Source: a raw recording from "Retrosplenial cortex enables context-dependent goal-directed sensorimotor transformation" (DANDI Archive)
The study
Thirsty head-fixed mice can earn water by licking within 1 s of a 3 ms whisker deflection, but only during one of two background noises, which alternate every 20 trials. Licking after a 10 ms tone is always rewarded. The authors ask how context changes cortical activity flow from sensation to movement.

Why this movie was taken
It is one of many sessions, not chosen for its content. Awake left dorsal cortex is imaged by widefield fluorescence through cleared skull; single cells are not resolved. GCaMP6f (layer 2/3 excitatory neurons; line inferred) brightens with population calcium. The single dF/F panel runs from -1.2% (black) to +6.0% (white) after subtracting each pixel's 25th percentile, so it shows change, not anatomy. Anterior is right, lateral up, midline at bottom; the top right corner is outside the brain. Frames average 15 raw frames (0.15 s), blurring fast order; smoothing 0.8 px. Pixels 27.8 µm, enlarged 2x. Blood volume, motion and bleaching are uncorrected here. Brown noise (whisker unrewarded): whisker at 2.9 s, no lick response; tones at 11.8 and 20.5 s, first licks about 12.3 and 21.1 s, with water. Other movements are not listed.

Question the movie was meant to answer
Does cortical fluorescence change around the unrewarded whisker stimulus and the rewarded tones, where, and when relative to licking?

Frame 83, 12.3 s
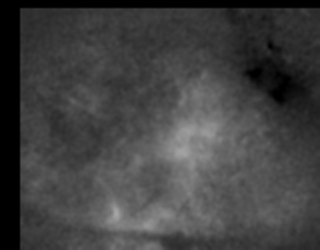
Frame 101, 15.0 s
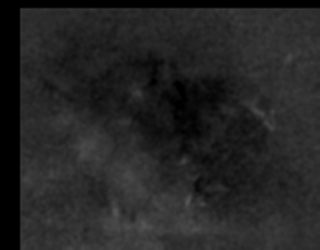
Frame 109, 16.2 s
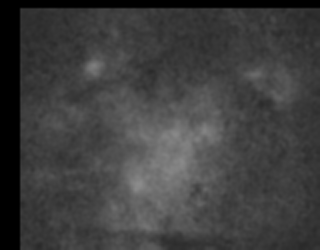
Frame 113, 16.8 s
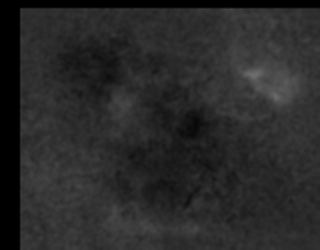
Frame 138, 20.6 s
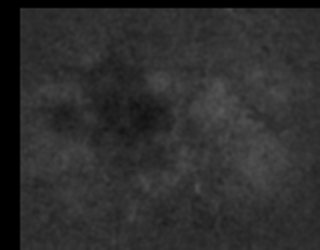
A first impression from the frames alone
Two distant compact foci repeatedly light up together with quieter tissue between them. Seen: the pair appears around 10.8, 15.8, 24.3, 25.1 and 25.5 s, clearest at 25.5 s. Notes report a local correlation of about 0.65 and the same pairing in another session. Separate compact foci are hard to get from uniform brightness changes. Inference: a shared cortical or thalamic input, or direct connections, link them. The background names no such pair.

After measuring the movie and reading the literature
Two distant touch-area spots repeatedly brighten together
In two recordings from one mouse, two small patches of cortex about 3 mm apart, possibly the primary and secondary touch areas for the same rear body part, often but not always brighten together; three other mice did not clearly show the same pair.

What could not be tested comes first: there is no body map, limb video, blood correction, tracing or silencing here, so body part, cause and wiring are inferred.

The spots themselves are real. In mouse RD055 a lateral patch, beside the auditory and secondary somatosensory positions, and a posteromedial patch brighten together with dimmer tissue between. By a fixed threshold, 4 of 8 lateral peaks and 3 of 4 medial peaks are paired, mostly within one burst near 24-26 s. Four of the reader's five times pass; 15.8 s is mainly lateral. The areas are therefore loosely coupled.

The correlation is 0.69, and 0.58 after removing shared and edge signals, above every circular shift, each spot being the other's strongest distant partner. It survives dropping the bursts, and only 0.13% of random equally spaced pairs match it.

Processing could matter. Averaging to 0.15 s could merge successive events into simultaneous ones, so order is unknown, but it cannot place two spots in one location pair repeatedly. Baseline subtraction is per pixel and does not link pixels. My spatial filter is not the source: the spots are visible unfiltered and fast correlation exceeds chance with four of five filters, though not the narrowest. This 30 s excerpt of a long session holds few events.

In the same mouse's second session the pair recurs (r=0.47, null maximum 0.30), but only 1 of 3 lateral and 2 of 5 medial peaks are paired. In three other GCaMP mice the counts are 2 of 10 and 2 of 20; the known whisker S1-S2 pair also failed my fast test there, so those absences say little. The GFP mouse shows slow covariation (raw 0.83) but no fast one (-0.03); injected real signals were barely recovered, so it only weakly excludes blood.

The likeliest biology is ordinary. The medial spot's offset from whisker S1, compared with the authors' forepaw offset, fits hindlimb or neighbouring S1. In the agouti, caudal S2 beside auditory cortex represents trunk and hindlimb, and matching S1-S2 links are reported across rodents including mouse (the nearest paper opened). A small leg, trunk or tail movement, or spontaneous activity along this pathway, would light both. The published mouse hindlimb S2 target agrees only roughly.

The passages read of the source paper do not describe the pair, and its figures were unavailable. What remains is a clear awake calcium example, in one mouse, of a probable known arrangement.

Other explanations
1. Blood or global brightness: about 8%. For: GFP raw r=0.83 and slow-corrected r=0.36 at these points; the GFP control has low power; vessel patterns at 9-11 s. Against: changes of about 1.2% within 0.3 s versus 0.2-0.3% in GFP, compact foci, partial r 0.58.

2. Motion of the image: about 4%. For: midline edge rises at 15.75-16.05 s. Against: no such change at 24.3-25.7 s, no paired bright and dark fringes at the foci.

3. Chance overlap of two independently active areas: about 8%. For: one mouse, few events, three of four paired peaks in one burst, incomplete pairing. Against: shift and random-pair nulls in two sessions.

4. Different areas, for example auditory or posterior insular cortex with parietal cortex, driven by arousal or self-made sound: about 11%. For: proximity to the auditory position. Against: the clearest events are over 3 s after the last tone; arousal is usually broader (general knowledge).

5. An undescribed link not between matching body maps: about 4%. Nothing favours it.

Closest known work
Nearest opened: PMC6339897 (passages). Agouti S2 mirrors S1, hindlimb and trunk caudal beside auditory-responsive cortex, dense projections between matching points (forelimb injected); states the topographic S1-S2 link for mouse (citing Carvell and Simons 1987, not opened). Same: layout and link. Differs: anatomy and mapping, no spontaneous activity. Left as new: only an awake, layer 2/3 calcium example in one mouse, with body part unproven.

PMC6814845 (passages): mouse voltage imaging with primary and secondary hindlimb regions in view, spontaneous correlations and a hindlimb S1 seed map. Differs: mostly light anaesthesia; I found no stated hindlimb S1-S2 value.

PMC5328594 (passages): spontaneous mouse GCaMP maps with hindlimb S1 seeds. Differs: spike-triggered maps; no isolated pair in the passages read.

PMC10861531 (passages): function of mouse hindpaw S2; manipulation, not co-activation. PMC8795561 (passages): fMRI, S2 gets mostly direct S1 input; forelimb, anaesthesia. PMC10097678 (passages): same line, forelimb stimulation.

Recalled only, not found by search: Mohajerani 2013, Vanni and Murphy 2014.

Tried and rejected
Same-coordinate pair in other mice: not clearly found in 3 of 3, though the whisker S1-S2 positive control also failed there. Raw correlation as evidence: rejected, GFP gives 0.83. GFP as a strong exclusion: rejected after signal injection. One burst carrying the whole correlation: rejected. Filter artefact: four of five main-movie filters, including none, keep fast r above null; the narrowest does not. Clean lead or lag: none in the main movie. RD054's displaced partner: suggestive only. 15.8 s as a paired event: fails the count.

